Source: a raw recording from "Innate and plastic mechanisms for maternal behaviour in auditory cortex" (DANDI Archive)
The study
Virgin female mice can learn to retrieve isolated pups while co-housed with a mother and litter. The authors image calcium in excitatory or inhibitory neurons of female auditory cortex during tones, pup calls and calls morphed in tempo, and ask how much sensitivity to calls is innate and how experience and oxytocin shape it.

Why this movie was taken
It is one of many recordings made to compare sound responses between females with different pup experience. This one is a lactating mother (C57BL/6), left auditory cortex in vivo, hearing pure tones in half-octave steps. Two-photon imaging of a calcium indicator (not named) in excitatory neurons; a cell brightens as calcium rises with firing. One grey panel. The clip runs 0 to 58.62 s (230 frames, about 0.26 s apart), from raw frames 926-1159 of 1450. Sound times and scale are not given, so brightening cannot be tied to a particular tone. A 5-frame (1.3 s) running mean and slight smoothing blur brief events; fine flickering grain is photon noise. Contrast is fixed within the clip; motion and bleaching are uncorrected; the view may be rotated or mirrored. The excerpt was not chosen for its content and may be uneventful.

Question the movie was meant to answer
Do excitatory neurons in a mother's auditory cortex change their calcium signal while pure tones are played, and which cells do so?

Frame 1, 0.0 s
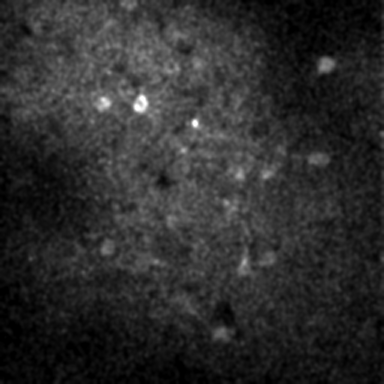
In this mother's auditory cortex, excitatory neurons receive sound-driven input from the thalamus and from each other. A tone that matches a cell's tuning can push it to fire, while local inhibitory neurons, not shown here, limit how many cells join in. Each spike opens voltage-gated calcium channels, and the indicator brightens as calcium enters, then fades over a fraction of a second to seconds as pumps clear it. The experiment asks which cells show such rises during tones; in auditory cortex generally, responses are sparse and neighbouring cells can prefer different frequencies.

At the start, a few cell bodies stand out from a diffuse neuropil of dendrites and axons. The brightest soma is a ring around a dark centre, as expected when the indicator stays in the cytoplasm and out of the nucleus; a dimmer neighbour lies beside it. A smaller compact spot nearby is probably a process cut in cross-section or the edge of a cell. Lower down, a tapering cell with a thin process resembles a pyramidal neuron and its dendrite. The dark gaps are probably vessels or unlabelled cells.

One frame cannot separate firing from high indicator expression or resting calcium, so the bright cells are only candidates for activity. Changes from this baseline will tell.

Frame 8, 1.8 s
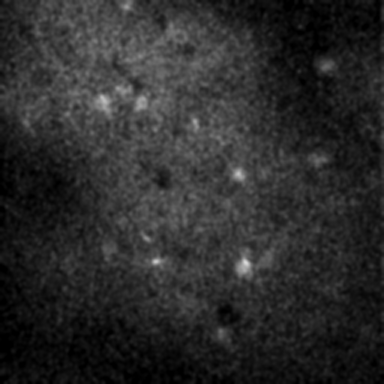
The ring-shaped neuron is probably clearing calcium from activity that began before the clip. Its soma dims steadily from the first frame, losing more than half of its signal by 1.5 s, and its dark nucleus blurs. The compact spot fades too, becoming elongated.

Meanwhile the tapering cell probably fires: its soma roughly doubles in brightness within about a second while keeping its place. Its thin process drops out as the body becomes rounder. A curved fragment and a second small bright spot light up nearby, perhaps processes of an active cell. The mid-field soma brightens late, as its neighbour fades, and may be firing as well.

The fixed pattern of vessels and neuropil is steady at first and loosens towards 1.8 s, so a small depth shift probably joins in at the end. In other awake mice, axial shifts of a few microns alter thin processes far more than somata about 10 µm across [PMC7318612], so the changes in outline and in processes are the least secure evidence here. The neuropil shows no clear shared rise.

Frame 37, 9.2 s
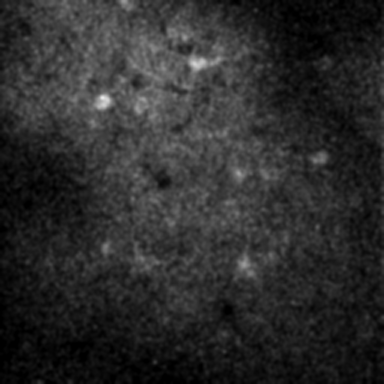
The mid-field neuron probably fires here. Its soma is faint at 3.1 to 4.4 s, peaks near 5.9 s at more than twice that signal and has mostly faded by 7.9 s, a time course that fits calcium entry followed by clearance. Its immediate neighbour and the compact spot peak within about 0.3 s of it, and the neuropil around them rises by several percent at 5.6 s. This looks like a small shared event rather than one isolated cell. The tapering cell rises later, peaking near 7.4 s.

A depth shift dims several somata together around 2 to 3 s, but the vessel and neuropil pattern then recovers, so it explains little of the later rises. The thin processes at 5.6 s, and the curved fragment and small spot that return at 6.7 s, could be active or slightly refocused neurites.

By 9.2 s an upper soma with a process lights up from a faint trace, rising in under a second and probably firing. The ring-shaped cell stays dim; the cell that remains bright is its neighbour. No tone can yet be assigned.

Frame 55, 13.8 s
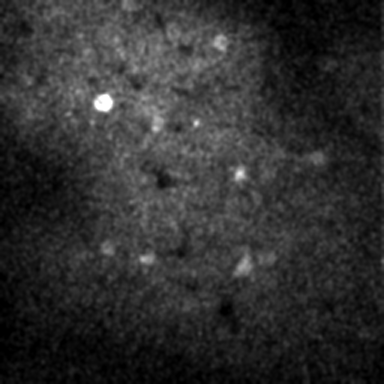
The mid-field neuron fires again, more strongly, in one of the clearest calcium transients so far. Its soma is faint at 9.2 s, bright by 10.0 s and peaks near 11 s, then loses half its signal in roughly 3 s without moving. Its immediate neighbour and the ring-shaped cell brighten more weakly at 10.5 to 10.8 s, small spots that may be neurites appear nearby, and the neuropil rises about 5% at 10.2 s. Shared input to this group is likely, though its source is unknown. The upper soma peaks near 9.7 s and fades with its process, as expected of a burst and its clearance.

The ring cell's neighbour is moderately bright until 13.1 s, then jumps to the display ceiling by 13.8 s, almost certainly by firing. Over the same last second the surrounding neuropil brightens by about a tenth and two small structures beside that cell begin to light up. The tapering cell has just passed a smaller peak at 13.3 s.

The vessel and neuropil pattern stays close to its average, so refocusing explains little of these rises. They could be driven by sound or arise within the network.

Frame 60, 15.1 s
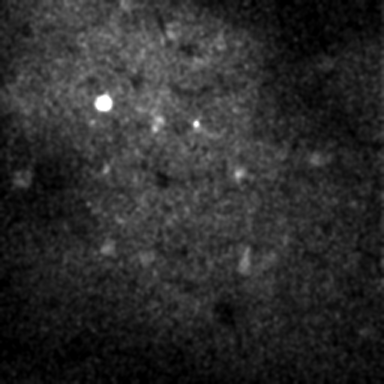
Several neurons and the surrounding neuropil brighten together here, the first clear population event. The neuropil peaks near 14.1 s, about a tenth above its level a second earlier and most strongly in the upper field, around the ring cell's neighbour. Neuropil calcium chiefly sums the activity of many axons and dendrites [PMC5519560], so many local processes probably became active at once.

The ring cell's neighbour sustains its strong rise. Its whole body sits at the display ceiling from 14.1 s, hiding the true peak, and its filled centre probably reflects clipping rather than indicator entering the nucleus. A soma between this cell and the compact spot peaks near 14.6 s and is fading by 15.1 s, a brief burst. The compact spot brightens by 14.8 s with a thin process beside it, and a faint soma at the opposite margin is brightest at 15.1 s. The tapering cell and the mid-field soma dim, consistent with clearance from their earlier rises.

The vessel pattern does not change with the event, so a shared input or local recurrent drive fits better than drift. Whether a tone supplied it is unknown.

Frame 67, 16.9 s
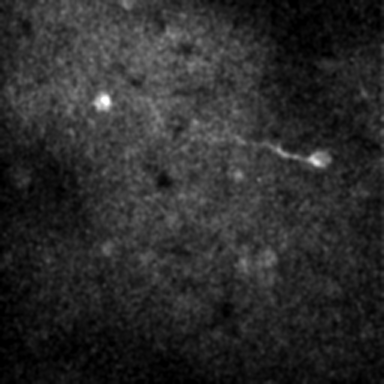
A neuron at the edge of the dim region starts a strong burst that fills both its soma and a long tapering process, probably its dendrite, with calcium. Its soma has been visible in the same place at a nearly constant low level. From 16.4 s it climbs steeply, reaching more than three times its earlier signal by 16.9 s, and the process becomes traceable at the same time. A cell already in focus that brightens in place, against an unchanged vessel and neuropil pattern, is better explained by firing than by refocusing. Somatic spikes that spread back into the dendrite would give this joint rise.

The process runs towards the compact spot, but the spot is fading as the dendrite brightens. The alignment hints that they belong together, whereas the opposite time courses argue against it.

The ring cell's neighbour drops below the display ceiling over part of its body from about 15.9 s, consistent with slow clearance after its burst. The soma between it and the spot fades to a faint strand, the tapering cell fades after its earlier rise, and the neuropil surge has passed, falling back by about 16.4 s.

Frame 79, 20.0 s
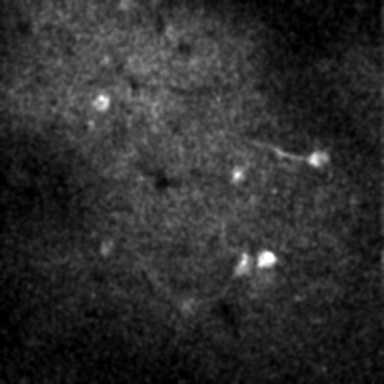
Two neurons fire strong bursts about a second apart. The long-dendrite neuron continues its rise to a peak near 17.7 s, its soma touching the display ceiling and its dendrite brightest at 17.9 s. Both then fade smoothly; the soma's signal halves in about 3 s, and the far, thinner end of the dendrite is lost first. That decline is what calcium clearance predicts, although slight refocusing may trim the tip.

The rounder neuron beside the tapering cell is faint at 16.9 s, shows a ring around a dark nucleus by 17.4 s and peaks near 18.4 s. Parts of it stay at the ceiling through 20.0 s. It holds its position, so calcium entry explains the rise. Common input could link the two cells, but one near-coincidence cannot show it. The neuropil rises only slightly around 18 s.

By 20.0 s the tapering cell and the mid-field soma brighten together, and the neuropil starts to rise again with them, so this looks like the start of another shared event. The ring cell's neighbour dims slowly and its dark nucleus returns, continuing its clearance.

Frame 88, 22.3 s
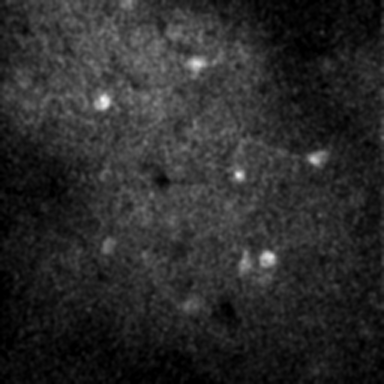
A second population event passes through the field. The neuropil peaks near 21 s, roughly a tenth above its level two seconds earlier, and three neurons peak around it: the tapering cell at 20.2 s, the mid-field soma at about 21.2 s and the upper soma at 21.8 s. The upper soma, barely detectable at 20.0 s, brightens together with its process in the same place as at 9.2 s and has already lost much of its signal by 22.3 s. This repeats its earlier burst and clearance, so firing is now the better reading. The lower neuron beside the dark gap gives a small rise near 21 s.

The rounder neuron shows the decay that clipping had hidden: it falls below the ceiling after about 21 s and its dark nucleus returns at 22.0 s. The long-dendrite neuron keeps fading in soma and process, about 4 s after its peak.

The vessel pattern holds through the event, which favours shared synaptic drive. The cells are spread over about 1.6 s, so they may be recruited in turn or respond with different delays; sound timing would be needed to tell.

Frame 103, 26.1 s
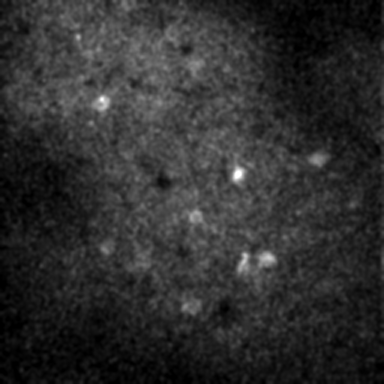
The lower neuron beside a dark, vessel-like gap fires a burst. Its soma is dim at 22.3 s, climbs to a peak near 24.1 s and loses half of its rise by about 25.3 s, all in the same place. The rounder neuron nearby stays almost steady through the peak, so a local calcium rise and clearance fits better than refocusing. The brightest part is one side of the soma, perhaps the thicker cytoplasm beside the nucleus. By 26.1 s the cell is a faint ring near its starting level. The vessel pattern wavers slightly around 23 s, too little to account for this.

The neuropil stays low through this burst, so the cell acts largely alone. From 25.6 s that changes. The mid-field soma climbs to the display ceiling, a new soma appears as a faint ring between it and the lower cells, the tapering cell returns as a thin, bent body, and the neuropil rises by about a tenth by 26.1 s. A new shared event is probably beginning.

The upper soma has faded, consistent with clearance.

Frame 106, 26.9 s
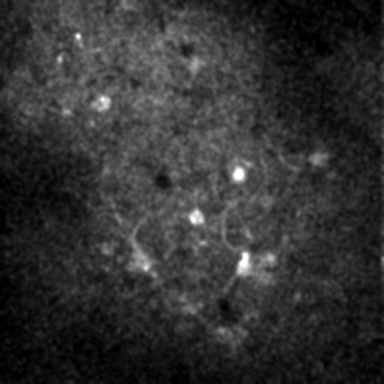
The circuit produces its largest population event so far. The neuropil peaks at 26.9 s, about 17% above its level two seconds earlier and more in the lower field, while at least four neurons brighten together. The tapering cell reaches the display ceiling as processes emerge from both its ends. A farther neuron, only a haze at 26.1 s, gains a soma and a forked, dendrite-like process. The new soma between them grows from a faint ring to a bright body, and the mid-field soma stays at the ceiling. Calcium filling dendrites as well as somata would reveal these outlines without any movement, and the vessel and neuropil pattern shows no matching change.

Slight refocusing may still contribute, because the rounder neuron dims and becomes irregular over the same second and the lower neuron fades. The running mean may also have smoothed a sharper onset.

The ring cell's neighbour changes little, so the event does not recruit every cell. Neurons receiving common input, from the thalamus or from each other, would fire together like this. A tone could be the trigger, but auditory cortex also generates coordinated activity without sound [PMC3527822].

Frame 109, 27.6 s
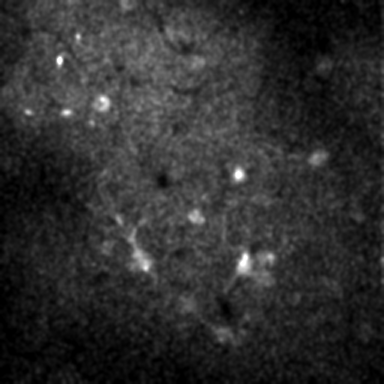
The population event subsides and its neurons begin to clear calcium. The neuropil falls by about 8% from its peak by 27.6 s. The soma between the forked neuron and the mid-field soma dims quickly from 27.1 s while holding its place, completing a brief burst. The mid-field soma dims a little. The forked neuron peaks later, near 27.4 s, with its branches now traceable, so it either fired longer or was recruited last.

The tapering cell's soma stays near the display ceiling and its process toward the dark gap persists, while the curved process shrinks to a faint straight segment. Thin dendrites have little signal to lose and can clear faster than somata, but a slight move out of the plane would look the same.

Near the ring cell's neighbour, three small spots brighten as a fourth fades. They may be active neurites crossing the plane. The neighbour itself keeps its dark nucleus and hardly changes. In the dim region beyond the long-dendrite cell, a faint soma begins to emerge.

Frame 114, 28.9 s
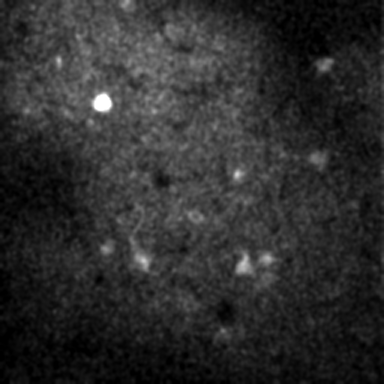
The ring cell's neighbour fires a second strong burst, about 15 s after its first. It was already in focus, with its nucleus dark, and changes little until 28.2 s. Its cytoplasm then brightens in place from 28.4 s, and the whole soma reaches the display ceiling by 28.9 s. The small spots around it fade meanwhile, so a local calcium rise explains this better than a brighter plane. The running mean probably stretches a sharper onset. The neuropil recovers only slightly from its earlier fall, so this burst belongs to a much smaller event. A repeated tone could drive both bursts, but so could spontaneous firing.

The soma between the forked neuron and the mid-field soma returns to a faint ring in the same place, completing a rise and fall of roughly 3 s. The mid-field soma, tapering cell and forked neuron also dim, as expected while calcium is cleared; the thin process toward the dark gap drops below visibility first.

The dim-region soma brightens steadily from 27.6 s, perhaps firing weakly.

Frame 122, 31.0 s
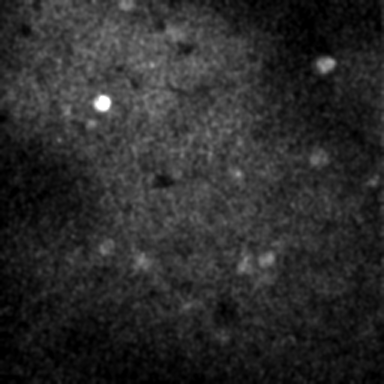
The dim-region neuron probably fires. Its soma rises in a first small step to 29 s, dips, then climbs again from 30.2 s to a peak near 31 s, by which time its signal has risen severalfold from 27.6 s. It keeps its place and the vessel and neuropil pattern is steady, so calcium entry is the likely cause. Around 30 s it shows a ring around a darker centre, which suggests that its nucleus excludes the indicator. The rounder neuron does not share the rise.

The ring cell's neighbour stays at the display ceiling throughout, so its decline is hidden, but its bright outline holds until 29.9 s and then shrinks slightly, as after its first burst. A small body just beside it brightens in place to 29.7 to 29.9 s and fades by 31.0 s; it could be a neighbouring cell firing weakly or a process crossing the plane.

The forked neuron, tapering cell and mid-field soma keep fading towards their earlier levels, and thin branches drop out with them. The neuropil makes a small rise near 29.4 s, mainly in the upper field, then falls.

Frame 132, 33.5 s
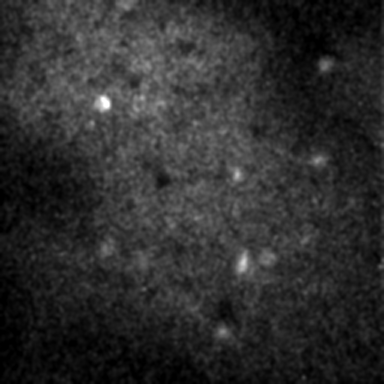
The tapering cell probably fires again. Its dim body brightens from 31.2 s, reaches the display ceiling near 32.3 s and is fading by 33.0 to 33.5 s, while the rounder neuron beside it dims slowly. Opposite trends in adjacent cells, with a largely steady vessel pattern, favour a local calcium rise over refocusing, although the cell narrows as it fades. The neuropil is flat during this rise, so the cell acts largely on its own.

The ring cell's neighbour is clearing calcium from its second burst. Its soma shrinks below the display ceiling gradually and unevenly until, by 33.5 s, one side stays bright while the rest is dimmer. As after the first burst, the decline takes several seconds, which residual spiking could prolong. The dim-region soma also fades after its peak near 31 s, but remains well above its level before 27 s.

A neuron on the far side of the dark gap brightens from 32.3 s to a peak near 33.3 s, alongside a faint strand, so firing is plausible. The mid-field soma begins to brighten by 33.5 s.

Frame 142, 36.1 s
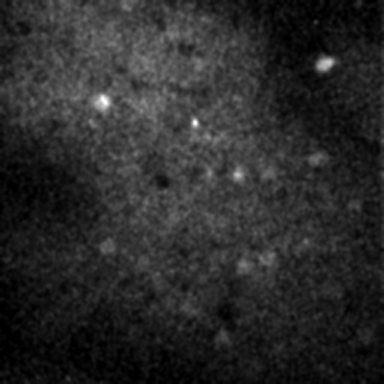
Another population event sweeps the field, followed by a strong burst in the dim-region neuron. The neuropil rises about a tenth between 33 and 34.3 s. The mid-field soma brightens with it at 34.0 to 34.3 s, and the ring-shaped cell, dim since the first seconds, recovers to about a third of its opening signal. This looks like shared drive reaching many processes but few somata strongly.

The dim-region soma was still raised from its previous rise. It climbs from 34.3 s to a peak near 35.5 s and dims a little by 36.1 s, in place, while the adjacent long-dendrite neuron fades slightly. A local burst is likely, arriving about a second after the neuropil peak.

The compact spot in the upper neuropil is barely detectable at 34.6 s and intense by 35.3 to 35.8 s, in the same place as at 0 and 14.8 s. It is too small for a soma and is probably a neurite in cross-section that has become active, though slight refocusing could add to it.

The tapering cell becomes rounder as it fades, and the ring cell's neighbour keeps dimming slowly, both consistent with clearance.

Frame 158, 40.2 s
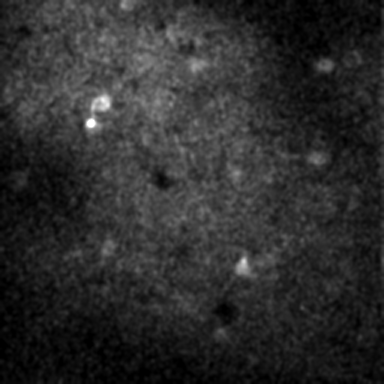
A neurite close to the ring cell's neighbour becomes strongly active, or moves into view. A small spot beside that soma emerges from 37.1 s, nears the display ceiling by 38.1 s and stays there, while a thin stalk appears to join it to the soma and a longer process extends from the soma's other side. The processes suggest a dendrite or axon bending through the plane, though a separate cell passing close by is possible. The soma does not brighten; its dark nucleus returns as it continues to clear. If the neurite is its own, the calcium rise is local to the branch rather than driven by somatic spikes. A soma at the far margin brightens by 39.2 s and one beside the forked neuron slightly at 38.1 s, while the vessel pattern stays steady, so activity is at least as likely as refocusing.

The dim-region neuron fades gradually in place, completing the decline expected after its burst. The compact spot dims sharply by 36.9 s, with a smaller second rise near 38 s.

The tapering cell brightens again from about 39 s and has regained its pointed outline by 40.2 s, probably through new firing. The neuropil rises only slightly and slowly.

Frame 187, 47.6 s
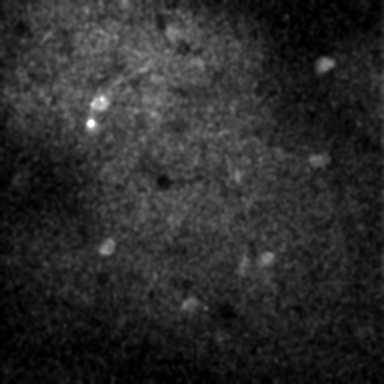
Four neurons fire within about two seconds. The lower neuron beside the dark gap, absent at 40.2 s and faint at 42.7 s, peaks at 44.0 s and is fading in place by 45.1 s, with one side again brightest. The rounder neuron follows at 44.5 s as a bright ring, the mid-field soma at 45.3 s, and the dim-region soma at 45.6 s, which is still raised but declining by 47.6 s. Each rises quickly and decays more slowly in place, as calcium entry and clearance predict. Their order suggests shared drive or recruitment from cell to cell, but chance overlap of separate bursts cannot be excluded. The neuropil rises only 2 to 3% near 44.8 s, so unlike earlier events this one involves few processes.

The tapering cell fades as the rounder neuron appears, mostly completing the decline from its peak near 40.4 s.

The small spot beside the ring cell's neighbour dims until about 46.5 s, losing its stalk, and then recovers by 47.6 s as the long process reaches the soma again. At the same moment the soma beside the forked neuron begins to brighten.

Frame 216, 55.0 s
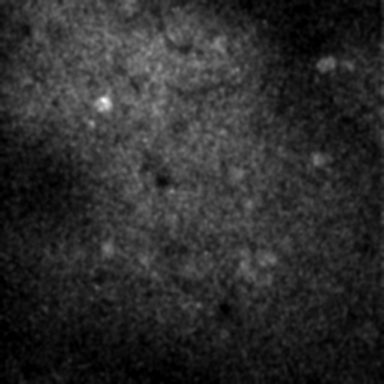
The soma beside the forked neuron fires a clear, brief burst. It had sat at a low, steady level, begins to rise just before this interval, peaks at 48.4 s as a bright ring around a dark nucleus, at more than twice its usual signal, and falls halfway back in about a second, all in place.

The small spot and stalk beside the ring cell's neighbour light up with it, along with the longer process and the soma at the far margin. The spot, margin soma and process were active together near 38 s, so this may be a recurring group of co-active cells and branches, although a return of the same depth could mimic it. The soma joined to the spot again does not brighten, which favours a branch-local calcium rise if the branch is its own.

The dim-region neuron falls until about 49.5 s, then makes a small second rise near 50.5 s. The lower neuron completes its decline.

A real plane shift follows. Around 52.5 to 54 s the vessel and neuropil pattern changes and several somata dim together, so the late blurring, the merged shape of the tapering and rounder cells and part of the spot's fading should not be read as firing.

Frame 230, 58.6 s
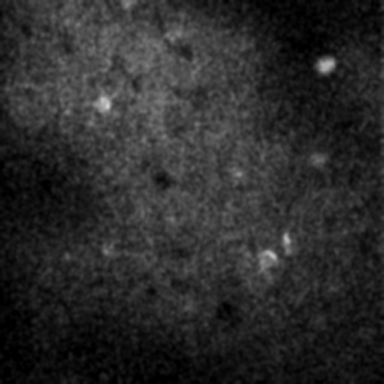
The dim-region neuron fires another strong burst. Its soma brightens in place from about 55 s, is near its peak at 56.3 to 56.8 s and declines only slightly by 58.6 s, while the nearby long-dendrite neuron changes little. The plane has by then recovered from the shift near 53 s. A small body beside it peaks near 55.8 s and is gone by about 58 s; it could be an active neurite or a brief refocusing. This cell has now peaked near 31, 35.5, 45.6 and 56.3 s, with a smaller rise near 50.5 s. The intervals are irregular, which gives no support for a fixed repeat, so neither a recurring tone nor spontaneous firing can be preferred without sound times.

The rounder neuron brightens late into a crescent around a darker centre, just after a small elongated body appears abruptly beside it at 58.1 s. Both could be active, but the fixed pattern loosens modestly in the lower field at the same time, which favours a small plane shift. The mid-field soma returns only faintly.

The ring cell's neighbour changes little. The clip ends with firing confined to few cells, no neuropil surge in these last seconds and no demonstrated tone response.

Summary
In auditory cortex, thalamic and local input can make excitatory neurons fire, while inhibition limits how many join. Spikes admit calcium, brightening the indicator until it is cleared. Here individual cells burst against a neuropil that itself surges. Shared rises of roughly a tenth or more come near 14, 21, 26.9 and 34.3 s, with smaller ones near 5.6 and 10 s, and several neurons peak with them. The largest, at 26.9 s, lit up the tapering cell, the forked neuron with its branches, a soma between them and the mid-field soma. Other bursts came with little neuropil change: the long-dendrite and rounder neurons (17.7 and 18.4 s), the lower neuron (24 and 44 s), the dim-region neuron (31, 45.6 and 56 s) and the soma beside the forked neuron (48.4 s).

The plane was mostly steady. The fixed pattern of vessels and neuropil changed clearly only around 2-3 s and 52.5-54 s, and slightly near 23 and 58 s. Wobble of a few microns could still alter thin processes. The ring-shaped soma of the first second fades early; the cell that burst at 13.5 and 28.4 s is its neighbour.

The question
The movie answers this partly. Some excitatory neurons clearly change their calcium signal during the tone session. The best evidence comes from cells that were already in focus, rose in place and cleared smoothly: the ring cell's neighbour, the long-dendrite neuron, the rounder neuron, the mid-field soma (5.9, 11, 21, 26.9 s), the lower neuron and the soma beside the forked neuron. The tapering cell and the thin processes are weaker because their outlines also change. Whether tones caused any rise is not answered. Neither the bursts nor the surges keep a convincing fixed rhythm, sound times are missing, and cortex also produces coordinated activity spontaneously [PMC3527822]. One mother cannot show an effect of pup experience.

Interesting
1. The neuropil surges and cell bursts overlap only in part. The mid-field soma and tapering cell tend to follow the neuropil, whereas the long-dendrite, lower and dim-region neurons mostly do not. In visual cortex, neuropil responses were more reliable than those of nearby somata [PMC5519560], so the surges could mark stimulus-driven input reaching many processes while few somata fire. Confidence in the surges is high, in their cause low. Aligning neuropil and somatic traces to tone times, and to silence, would test it.

2. The small spot joined by a stalk to the ring cell's neighbour brightens near 38 and 48 s without a somatic burst, together with a soma at the far margin. It could be a local dendritic calcium event, a process of another active cell, or a recurring depth. Confidence is low. A z-stack tracing the branch and faster imaging of branch and soma would separate these.

3. Clearance differs widely. The ring cell's neighbour takes roughly 10 s to lose half its signal after each burst, the long-dendrite neuron about 3 s and the soma beside the forked neuron under 1 s. Prolonged low-rate firing is the likely reason for slow decay, but indicator level or calcium buffering could contribute, and clipping hides part of the first cell's decay. Confidence in the difference is moderate, in its cause low. Cell-attached recording with imaging would test it.

